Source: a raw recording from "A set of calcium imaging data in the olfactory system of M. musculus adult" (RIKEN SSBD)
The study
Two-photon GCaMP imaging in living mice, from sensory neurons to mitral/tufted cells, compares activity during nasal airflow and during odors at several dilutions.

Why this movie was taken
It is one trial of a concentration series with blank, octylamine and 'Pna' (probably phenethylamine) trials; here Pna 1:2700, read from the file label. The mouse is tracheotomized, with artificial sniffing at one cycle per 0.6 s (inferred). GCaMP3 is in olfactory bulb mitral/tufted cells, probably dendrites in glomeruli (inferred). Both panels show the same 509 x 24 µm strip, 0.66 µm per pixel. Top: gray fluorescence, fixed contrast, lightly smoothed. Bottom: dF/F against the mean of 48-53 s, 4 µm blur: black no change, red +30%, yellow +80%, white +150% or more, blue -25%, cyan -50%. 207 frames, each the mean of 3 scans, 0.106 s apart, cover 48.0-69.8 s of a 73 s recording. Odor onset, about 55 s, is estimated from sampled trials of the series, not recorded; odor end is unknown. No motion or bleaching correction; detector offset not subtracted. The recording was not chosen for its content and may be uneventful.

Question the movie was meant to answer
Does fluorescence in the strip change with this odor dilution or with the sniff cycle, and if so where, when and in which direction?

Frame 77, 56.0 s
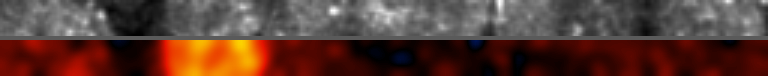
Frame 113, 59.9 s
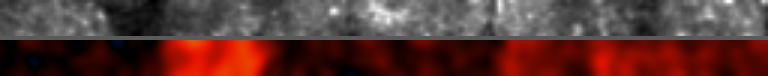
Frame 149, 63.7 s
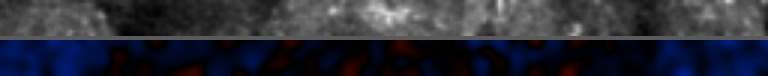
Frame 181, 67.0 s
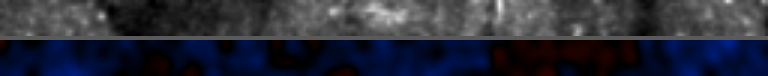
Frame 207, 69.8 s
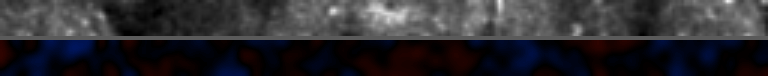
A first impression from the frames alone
Largest response of the right-end tufts comes when odor ends. Seen: these tufts peak near 24-26% early in the odor and weaken to about 10% by 61 s. They then leap within about 0.2 s to 44-48% at 61.4-61.7 s, in the same sniff in which the strong glomerulus gives only a reduced pulse, and fade over two or three sniffs. The left-end tufts and the stretch beyond the middle do not burst, so a general pressure or brightness step is unlikely. Earlier notes report the same burst in the other Pna trials and none in the blank. Known: OFF responses in glomeruli are described but rare. Inference: either inhibition built up during the odor (the response was shrinking) and its release gives a rebound, or this receptor prefers low concentrations and is driven as odor washes out. A washout preference should also give a burst as odor arrives, and none is seen at 55.3 s, unless onset is too abrupt.

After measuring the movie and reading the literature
Smell region responds most when odor stops
In one mouse's smell-processing center, one region responded weakly while an odor was present and most strongly in the sniff in which the odor apparently ended, in three of three trials with that odor and not in the one trial without odor; the cause is untested.

What cannot be tested comes first. Odor was not measured, its duration is not varied, sensory axons of these glomeruli are not imaged and inhibition is not blocked. The cause below is therefore inference, from one mouse.

What is seen is clear. Pna drives one glomerulus hard and the right-end tufts weakly. In the sniff in which the strong glomerulus gives only a part-strength pulse, the right end gives its largest response: 0.447 in the 1:2700 trial, against 0.13-0.22 during odor and 0.046±0.016 before it. The jump into that sniff is the largest of 33 in 3 of 3 Pna trials (0.30, 0.32, 0.30; next largest 0.11-0.12). The neighboring patch also ranks first in 3 of 3, but only narrowly at 1:900. The blank shows nothing at that time. The burst is in the gray panel too, with negligible image shift and little change in the dark strip. Averaging three scans blurs its timing but cannot place it in one territory.

Selectivity is graded, not absolute. Octylamine gives no patch burst but a small right-end jump (0.087), the largest of 33 in that trial although only z 1.9 as a peak.

Why would a region respond more to the end than to the odor? At onset the strong glomerulus passes a similar part-strength sniff, and the right end does not burst in 3 of 3 trials. What matters is then probably the preceding seconds of odor. Release from a hold fits best (about 65%), through circuit inhibition or through sensory neurons adapted or blocked by strong odor; the data do not separate these. Several measurements go against a simple rebound. The territory is net excited during Pna. Its decline is shared by other regions. Onset suppression is clear in only one Pna trial and absent in the patch. The right end also sags in the blank. Its delayed pulses during odor are not specific, since left and middle delay too.

A delivery transient stays possible (about 30%). In the blank the right end alone blips at 55.2-55.5 s, its largest jump of that trial, so it senses switching or trace odor. Equal bursts across a 9-fold label range argue against a surge, but the strong glomerulus is equally flat, so delivered concentration is uncertain.

OFF responses are known: 2% of responding glomerular regions (PMC3578271), and decrement-preferring mitral/tufted cells (PMC6397952). What remains new is a sniff-resolved case in mitral/tufted dendrites, repeated over three dilution trials. The source paper was not readable. Sensory-axon imaging, varied odor duration, an odor detector and local GABA-receptor block would decide the cause.

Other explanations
1. Delivery transient (surge, trapped vapor or contaminant at switching), about 30%. For: no stimulus record. In the blank the right end alone blips at 55.2-55.5 s (peak 0.097, z 2.1; excursion 0.174 against 0.081±0.024), and this is the largest of its 33 jumps (0.108). The small octylamine offset jump could be the same sensitivity. Against: no offset blip in the blank; burst size does not follow the 9-fold label range; the 1:2700 burst exceeds the steady response to 1:300. But the strong glomerulus is equally flat (0.52, 0.53, 0.55), so true concentrations may be similar or saturating, which weakens that argument.

2. Static preference for weak odor during washout (counted in the peripheral share). Against: no onset burst in 3 of 3 trials and no later sniff at higher label concentration. Not excluded if onset is abrupt and washout slow.

3. Ordinary sniff variation, under 3%: the offset jump is 2.5-3 times the largest other right-end jump in each Pna trial.

4. Movement, brightness, display or averaging artefact, about 2%.

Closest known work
Nearest, passages read: PMC3578271, mouse bulb; OFF calcium responses in 3% of responding juxtaglomerular cells and 2% of 91 responding glomerular regions, with latency following stimulus duration. Same: a transient calcium rise at odor end in glomeruli. Left as new: mitral/tufted dendrites (inferred), resolved by sniff, in three dilution trials, with stronger response at offset than during odor in a weakly excited territory.

PMC6397952 (passages read): a subset of mitral/tufted cells prefers concentration decrements between sniffs; adaptation or circuit mechanisms proposed. Same: output cells respond to a fall in concentration. Differs: spikes and controlled steps.

PMC8127944 (passages read): states that inhibition can induce rebound in tufted cells (citing Cavarretta 2018); precedent only.

PMC8059884 (passages read): suppressed mitral/tufted calcium nearly always accompanies suppressed glutamate input, which speaks against a purely lateral-inhibition account.

PMC3610170 (passages read): apparent offset responses from sniff bursts in awake mice; here the sniff cycle keeps its period.

PMC9352350 (passages read): paired dorsal glomeruli selective for beta-phenylethylamine; no OFF response in the passages.

PMC7335155 (passages read): odor antagonism in sensory neurons; no OFF response in the passages.

PMC4219419 and PMC8578712 (opened): nothing on OFF responses found.

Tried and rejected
- Odor-specific phase delay as a sign of early inhibition: the right end delays during Pna (-0.157 to -0.094 s relative to the sniff clock), but left and middle also delay. Rejected.
- Shrinking response as evidence of growing inhibition: shared by the strong and left regions. Rejected.
- Strict Pna selectivity: narrowed, because octylamine has a small right-end offset jump, largest of 33.
- Onset suppression as a general sign: clear in 1 of 3 Pna trials for the right end, and absent in the patch.
- Movement, brightness step, dF/F baseline: rejected.
- Later burst at higher label concentration: not seen.

